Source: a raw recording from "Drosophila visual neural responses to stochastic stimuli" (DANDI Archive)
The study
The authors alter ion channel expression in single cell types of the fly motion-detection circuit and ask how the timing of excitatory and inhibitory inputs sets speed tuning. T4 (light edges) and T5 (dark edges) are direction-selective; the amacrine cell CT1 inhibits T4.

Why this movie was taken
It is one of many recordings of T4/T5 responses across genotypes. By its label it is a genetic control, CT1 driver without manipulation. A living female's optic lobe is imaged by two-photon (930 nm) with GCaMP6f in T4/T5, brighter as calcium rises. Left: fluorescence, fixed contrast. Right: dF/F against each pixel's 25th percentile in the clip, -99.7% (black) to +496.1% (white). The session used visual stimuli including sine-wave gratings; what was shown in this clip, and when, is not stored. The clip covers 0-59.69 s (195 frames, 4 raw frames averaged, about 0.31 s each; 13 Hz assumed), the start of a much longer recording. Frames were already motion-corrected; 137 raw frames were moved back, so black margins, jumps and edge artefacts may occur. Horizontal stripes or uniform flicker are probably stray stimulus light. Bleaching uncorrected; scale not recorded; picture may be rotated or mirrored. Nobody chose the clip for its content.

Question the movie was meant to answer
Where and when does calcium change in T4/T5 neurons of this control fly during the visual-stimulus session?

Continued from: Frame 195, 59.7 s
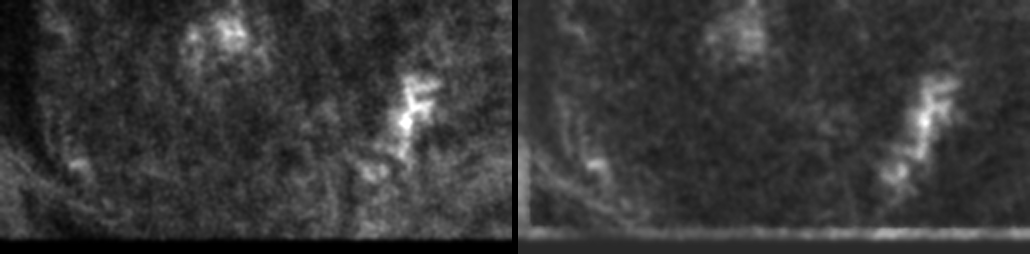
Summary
T4 and T5 neurons compute motion direction by combining excitation and inhibition that arrive at offset places and times. From other work, preferred motion depolarises them and calcium enters through voltage-gated channels, which GCaMP6f reports. CT1 inhibits T4 and should be intact in this control.

Most labelled neurites are near resting calcium at any one moment. Four times, however, a bright clump travels across the field as neighbouring neurites are excited in turn: toward the dense band at 11.4-13.2 and 23.7-25.5 s, and away from it at 33.8-36.0 and 46.5-48.3 s. Each crossing takes about two seconds, at roughly a quarter to a third of the field width per second, and any one place is strongly active for under a second. Other local responses, beside the band at 8.9-11.4, 21.8-23.4, 49.2-52 and 57.5-59.7 s, come before or after these waves. The 8.9 s pattern returns 48.6 s later in the same neurites and the same order. The waves are best explained by moving edges or bars crossing a retinotopic map. The view also jumps at times, which blurs some frames but does not account for the waves.

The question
The movie answers where and when, and partly why. Where: the waves run along a curved band of neuropil below mid-field, and the other responses lie beside the dense band, near the upper tissue edge and in the corner tissue. When: in episodes starting at about 8.9, 21.8, 33.5, 45.8 and 57.5 s, some 11-13 s apart, with quiet periods between, as at 3-8, 29-33 and 54-57 s. The frames from 33.8 to 36.0 s are the best evidence, because the tissue holds nearly still while the signal crosses it. Three other control flies show all four waves, with mid-field crossings within about half a second of these, so the responses are almost certainly driven by the visual stimulus. Its identity is not stored. The movie cannot firmly assign activity to T4 or T5, and without a comparison genotype it says nothing about CT1's role.

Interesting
1. Waves in the same direction share much of their path, while waves in opposite directions overlap little; those toward the dense band follow the outer edge of the arc and those away from it mostly an inner line. T4/T5 terminals tuned to opposite directions lie in separate lobula plate layers [PMC7069908, PMC5047565], so these may be two such layers. I am fairly sure of the separation in this fly, less so of the layers. Edges moved in known directions, with a layer marker, would test it.

2. The corner tissue and its fibre brighten with the first and third waves but not with the second and fourth, and the field stays slightly brighter after the third wave until the fourth. In the three other flies, stray light rises and falls in the same alternation. Waves one and three may therefore be light edges, carried mainly by T4, and two and four dark edges, carried by T5. This is a guess; the stimulus log or a T4-only driver would settle it.

3. View jumps fall mostly around responses (10.2-18.2, 22.5-23.4, 45.8-46.8 and 49.8-50.8 s), yet the third wave has none. The fly may move when stimulated, or bright travelling clumps may mislead the frame alignment. I favour neither. A calcium-insensitive red marker and tracked behaviour would separate them.

